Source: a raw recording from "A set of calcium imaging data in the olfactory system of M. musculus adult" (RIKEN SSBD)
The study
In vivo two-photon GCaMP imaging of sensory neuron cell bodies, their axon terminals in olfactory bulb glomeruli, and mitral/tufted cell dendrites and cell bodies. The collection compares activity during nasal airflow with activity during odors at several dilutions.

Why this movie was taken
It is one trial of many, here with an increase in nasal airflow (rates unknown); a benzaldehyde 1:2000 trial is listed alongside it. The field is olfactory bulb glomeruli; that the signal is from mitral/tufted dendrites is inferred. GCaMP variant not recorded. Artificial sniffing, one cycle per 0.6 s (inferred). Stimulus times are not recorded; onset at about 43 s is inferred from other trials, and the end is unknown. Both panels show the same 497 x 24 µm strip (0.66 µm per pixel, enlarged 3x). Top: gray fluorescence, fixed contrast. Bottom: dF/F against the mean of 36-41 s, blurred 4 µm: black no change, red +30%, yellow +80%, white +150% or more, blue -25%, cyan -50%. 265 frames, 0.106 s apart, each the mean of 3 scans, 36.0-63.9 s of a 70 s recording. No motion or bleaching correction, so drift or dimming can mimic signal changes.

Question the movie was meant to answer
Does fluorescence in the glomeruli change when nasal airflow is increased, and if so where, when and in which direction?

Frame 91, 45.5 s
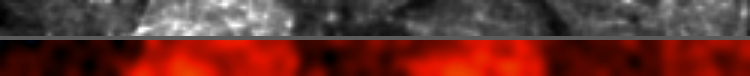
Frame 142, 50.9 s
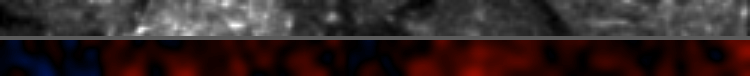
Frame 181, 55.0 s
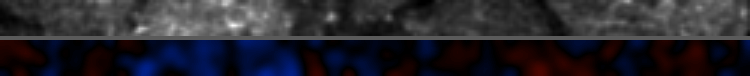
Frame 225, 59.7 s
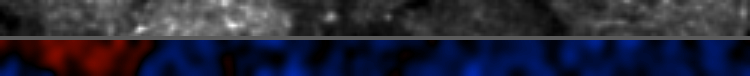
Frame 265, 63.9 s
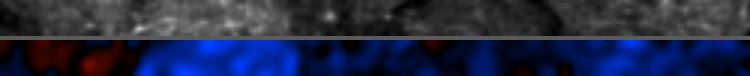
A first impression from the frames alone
Two adjoining glomeruli move in opposite directions on the slow time scale throughout the trial. Seen: at 47.1-49.5 s the dim neighbor is at or below baseline while the brightest is clearly raised. At 53.4 s, after the brightest has dropped, the neighbor is positive. From 58.3 s on it is raised while the brightest is well below baseline, with the sign change at their shared border. Both still pulse with sniffing. The reversal begins before most of the lateral drift, so it is not only the late effect in my summary. Inference: short-axon or periglomerular circuits could couple them antagonistically, with the neighbor disinhibited as the brightest declines. A slow change of focal plane remains a serious alternative.

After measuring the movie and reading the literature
One glomerulus drifts up while others fade
In one recording with raised nasal airflow, one dim glomerulus slowly brightens while the other regions fade, but this looks like an odd-one-out slow trend of unknown cause rather than two neighbors pushing against each other, because both darken together when an odor is given.

What cannot be tested comes first: there is one airflow trial, no repeat, no static label, no flow record and no manipulation of interneurons. The cause of what follows is therefore untested, and the claims cover one pair of glomeruli.

The late difference is real in this trial. At 58-60 s the dim neighbor N is at +15% and the brightest at -16%, against a slow baseline SD near 2%, whichever of four baseline windows is used. In-plane drift does not cause it. N's rise is under way by 56 s, when the shift is below half a pixel. Later its fine structure changes, so focus may contribute.

'Opposite throughout' does not hold. Both jump together at onset, and both correlate positively after 57.5 s. From 47.5 to 56.5 s the raw correlation over 15 sniffs is -0.55; without linear trends it is +0.66. That positive value reflects shared sniff-scale drive and does not rule out slow antagonism. But the negative value is weak evidence too: random walks of 27 sniffs reach -0.6 or lower in 14% of pairs.

The pair is not clearly special. Five of five other regions decline, and N correlates almost as negatively with the other four as with the brightest. N was already creeping upward before the response in both trials.

The odor trial is the most useful contrast. The brightest falls to about -40%; released from its inhibition, N should rise, but it falls to about -26%. Odor may engage other circuits, so this weakens antagonism rather than excluding it.

Several measurements go against my reading. Partial correlation of N with the brightest, given the others, is negative without detrending (-0.54, -0.38, -0.24), and at 47.5-56.5 s it is the most negative of ten pairs. At 46.5-50 s N lies 7.0 points below its pre-onset line (SE 3.1), as brief suppression would give. N does not creep during odor suppression. Detrended correlations of N with the two right regions after 57.5 s are negative.

On balance N is an odd-one-out slow trend, calcium or focus, beside a decline shared by the rest (about 60%). Coupling keeps about 12%. Glomerulus-specific airflow dependence is known (PMC13116878), and mixed excitation and suppression under odor too (PMC11908152). The likely source paper was not available. Interest is low.

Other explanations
1. Antagonistic coupling through short-axon or periglomerular cells (about 12%). 
- For: opposite trends after 47 s; negative partial correlations (-0.54, -0.38, -0.24); N below its pre-onset line at 46.5-50 s. 
- Against: in the odor trial N falls while the brightest falls, rather than being released; N's relation to four other regions is nearly as negative; after linear detrending the partial correlation is +0.74 at 47.5-56.5 s and +0.04 at 47.5-64 s. 
- Not excluded: detrending also removes any antagonism that is itself a trend, and odor may recruit other circuits.

2. Change of focal depth as main cause of N's rise (about 30%, overlapping the best explanation). 
- For: after 56 s N's spatial correlation to reference falls to 0.72 and fine contrast from about 0.16 to 0.14; lateral drift reaches 1.7 px. 
- Against: N rises by 56 s with spatial correlation at least 0.96 and shift under 0.5 px. 
- Not separable: structure also changes with activity (0.7 under odor, then 0.93-0.95).

3. In-plane drift across the border (under 3%). Against: 2 px shifts predict at most 0.6% in x and 2.8% in y; registered values agree.

4. Bleaching (under 5% for the sign split). It could lower all regions but cannot raise N.

5. Display or averaging. 
- The color panel's single 36-41 s baseline creates the opposite colors from trends, but the values hold for four baseline windows. 
- Three-scan averaging and smoothing act within 0.3 s or a few um, too fast or local to make a 10-s trend (inference). 
- The excerpt does matter: only 36-63.9 s of 70 s is available, so a longer drift of N cannot be judged. The 24 um strip may cut N.

6. Noise. Excluded for the late difference in this trial: about 30 points against a slow SD near 2%.

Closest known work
Nearest, PMC13116878 (passages read): awake-mouse glomeruli have stable, glomerulus-specific basal activity partly driven by airflow; cites Iwata 2017 for airflow responses in about 50% of glomeruli at sensory axons and about 80% at mitral dendrites. Same: airflow dependence differs by glomerulus. Different: ratiometric indicator, resting maps. Left as new: only the slow trend of one glomerulus against the others after a flow increase, in one trial.

PMC3027679 (passages read): deodorized airflow and its rate alter spontaneous mitral/tufted firing in anesthetized rats. Different: electrophysiology, not neighboring glomeruli.

PMC11908152 (passages read): mitral/tufted glomeruli in awake mice show mixed excitation and suppression to odor, attributed to intra- and interglomerular inhibition. Different: odor concentration, not airflow or slow drift.

PMC6367436 (abstract opening only): strong lateral inhibition was scarce, from a handful of unorganized surrounding glomeruli (~5%).

PMC6565375, PMC7304284 (abstract openings only): short-axon and periglomerular circuits that could carry the proposed inhibition.

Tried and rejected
- First script failed on a library argument; rerun as a check. 
- In-plane drift rejected. 
- Slow correlation rejected as a coupling measure: opposite trends produce it, and random walks often do too. 
- My earlier use of positive sniff-scale correlation as evidence against slow antagonism is withdrawn; it is shared fast drive. Also withdrawn as support: the slow r of +0.70 in the odor trial, since far halves give -0.31. 
- The regression of N on time and brightest is not used as proof, because time and a declining signal are confounded. 
- Sniff phase appears to advance in all regions; not interpreted, since a small frequency error would do it. 
- Outside this question: in benzaldehyde the brightest and N lose their sniff pulses while suppressed and the central dim glomerulus stays near +100%.

